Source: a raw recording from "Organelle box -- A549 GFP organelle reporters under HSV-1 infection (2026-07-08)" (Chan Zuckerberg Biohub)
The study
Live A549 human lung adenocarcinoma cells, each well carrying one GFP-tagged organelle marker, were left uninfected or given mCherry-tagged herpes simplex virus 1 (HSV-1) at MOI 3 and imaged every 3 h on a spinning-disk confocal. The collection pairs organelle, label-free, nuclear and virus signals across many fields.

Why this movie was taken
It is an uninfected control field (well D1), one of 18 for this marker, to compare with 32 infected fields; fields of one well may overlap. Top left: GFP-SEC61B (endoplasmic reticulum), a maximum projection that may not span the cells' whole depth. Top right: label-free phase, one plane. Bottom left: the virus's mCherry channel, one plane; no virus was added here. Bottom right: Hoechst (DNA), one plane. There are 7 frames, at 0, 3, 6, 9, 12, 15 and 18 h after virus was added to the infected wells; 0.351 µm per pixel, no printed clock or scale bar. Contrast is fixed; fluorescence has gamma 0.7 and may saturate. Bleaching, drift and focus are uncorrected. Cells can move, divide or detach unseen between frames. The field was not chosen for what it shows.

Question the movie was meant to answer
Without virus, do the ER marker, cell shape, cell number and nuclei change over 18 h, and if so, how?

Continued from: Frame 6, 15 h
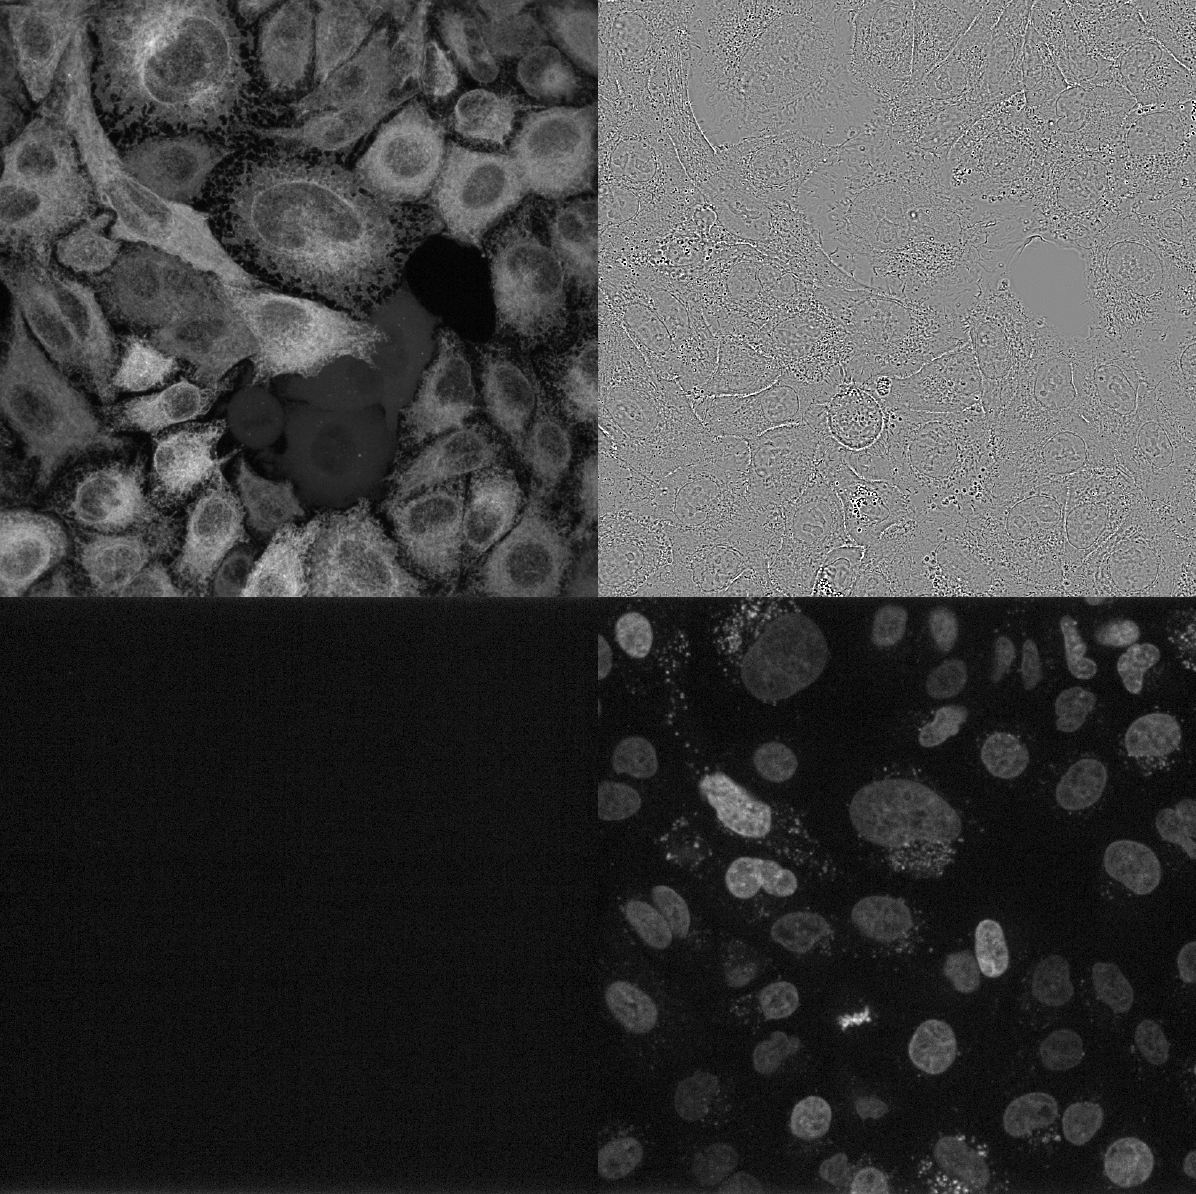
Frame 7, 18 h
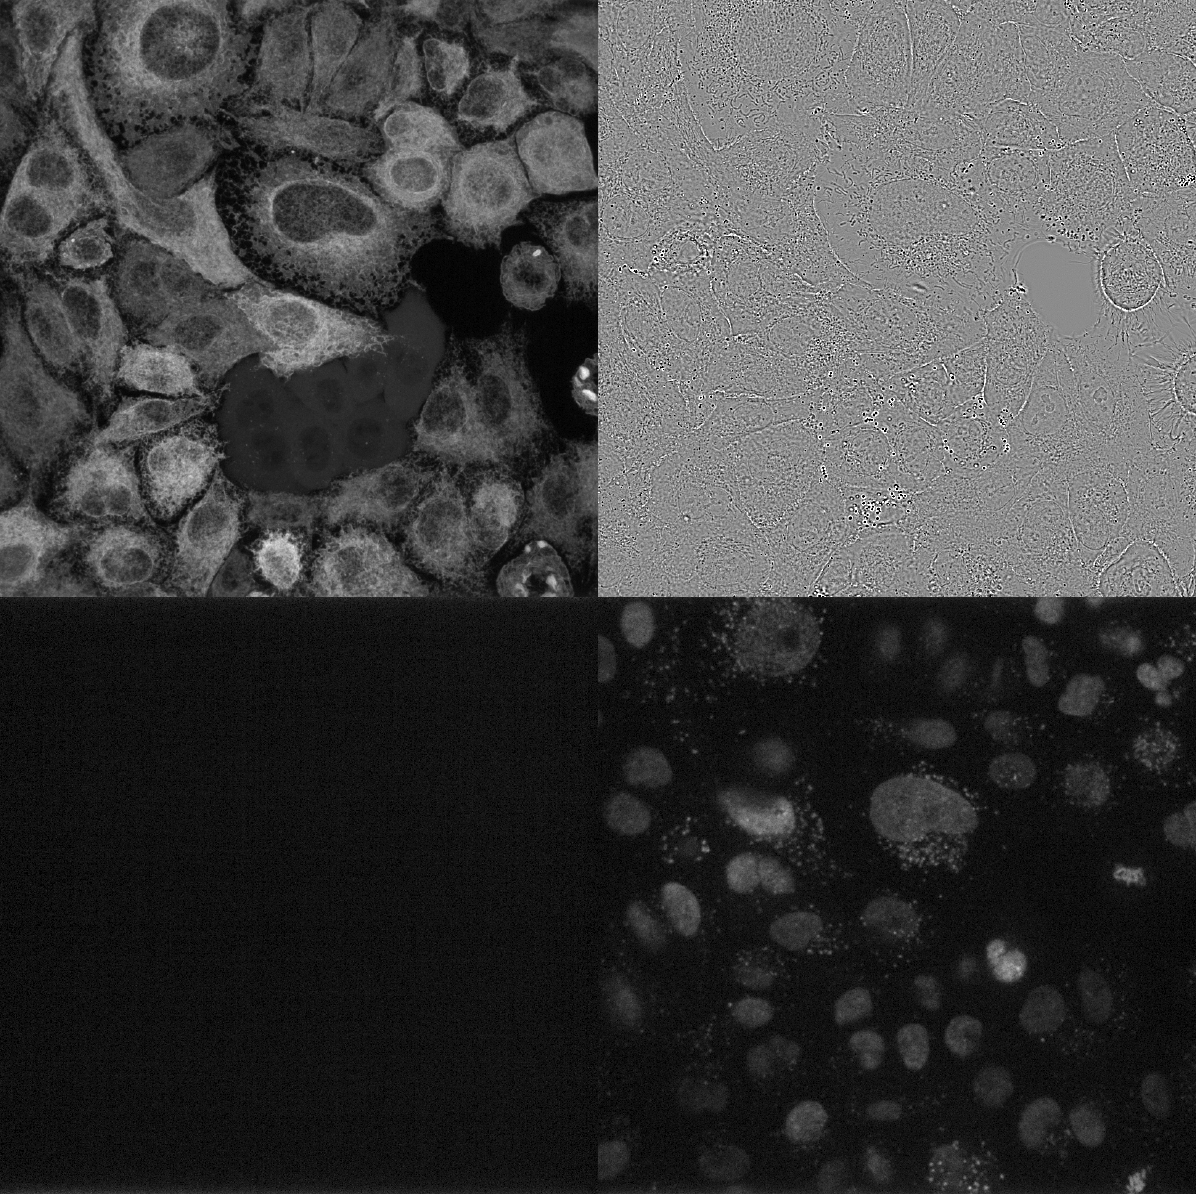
The uninfected cells are in a burst of division. The weak-marker group has gone from four nuclei to seven: the metaphase cell has probably given two daughters, now flattened against the island, and two of its three interphase neighbours have probably also divided. The daughters rebuild a flat sheet but still show no ER network, so the weak marker is inherited.

Two more cells round up around condensed chromosomes, one beside the large gap and one at the lower edge. A third, cut off by the field's edge, is also round, with chromosomes unseen. Those nearest the gap leave radiating retraction fibres and reopen substrate. ER is cleared from around the chromosomes, and bright GFP-SEC61B clumps appear, probably stacked or aggregated ER, so such clumps alone cannot signify infection.

Near the upper right, a cell with granular Hoechst and no clear ER rim may be in prophase. The large cell's nuclear notch has returned, filled with dense ER, supporting reversible deformation. mCherry stays dark.

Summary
Uninfected A549 cells crawl, spread and divide while keeping a continuous ER, the membrane network where SEC61B serves protein entry. At 0 h, spread islands border open substrate. By 3 h cells have moved into it, and flattening opens their peripheral ER into a visible network. Probable divisions have replaced single cells with small pairs by 6 h. Those daughters already have ER, most with nuclear outlines; by 9 h one pair has enlarged its nuclei about threefold and is crawling apart, while another seems to have rejoined into one cell with two nuclei. A likely prophase cell at 9 h has become two by 12 h, and more pairs appear by 12 and 15 h. Mitosis is seen most clearly at 15 h, when a weak-marker cell has rounded around a ragged chromosome plate, and at 18 h, when two more cells have condensed chromosomes. By then that group, which held four nuclei from the start, has seven. Migration and division cut open substrate from about 21% of the field to about 2%, but rounding cells reopen some at 18 h. The mCherry channel stays dark throughout.

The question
Partly answered. Yes, all four change without virus. Interphase ER keeps rims and networks in marker-positive cells, changing mainly with spreading (0–18 h), while rounded cells show cleared, clumped ER (18 h). Cells flatten, elongate and round up. Visible nuclei rise from the mid-to-high 40s to the high 50s (0 and 18 h), an approximate count that includes nuclei cut by the field's edges and traffic across them. Nuclei shrink and re-expand around division and deform reversibly; lobed and notched ones occur from the start. Because frames are 3 h apart, most divisions are inferred, and no death is established. Typical marker brightness within cells drifts down modestly, as it does in two other uninfected fields, but focus, bleaching, spreading and possible saturation prevent firm conclusions about marker level. One unselected field cannot set the normal range.

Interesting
1. The weak-marker cells may be a clone with aligned cell cycles: they hold four nuclei until 15 h, then seven at 18 h. Shared ancestry is plausible and synchrony tentative, since the group is small. Longer, faster imaging with lineage tracing and a FUCCI cell-cycle reporter would test both.

2. All three rounded cells at 18 h contain bright GFP-SEC61B clumps; two have condensed chromosomes and the third is cut off by the field's edge. A dividing cell in another uninfected well has similar clumps, but not every rounded mitotic cell in the control fields does. They could be mitotic ER stacking or aggregation caused by the tag; I am confident of the clumps but not of the cause. Staining an untagged ER protein in parental cells, with electron microscopy, would separate these.

3. The large cell's nucleus was already notched at 0 h; the notch was clear again at 12 h, mostly smoothed by 15 h and back at 18 h, facing dense ER and Hoechst granules. Centrosomal or cytoskeletal pressure on a possibly polyploid nucleus is a guess; the recurrence is fairly clear, though rotation could contribute. Fast 3D imaging with lamin and centrosome markers, brief nocodazole treatment and DNA-content measurement would test this.

4. Two probable sisters parted by a clear gap at 6 h share one borderless ER field with two nuclei from 9 to 18 h. Regressed cytokinesis would explain this and could be one source of binucleate cells here, but overlapping cells or a swap between frames remain possible. Imaging every few minutes with membrane and midbody markers would decide.

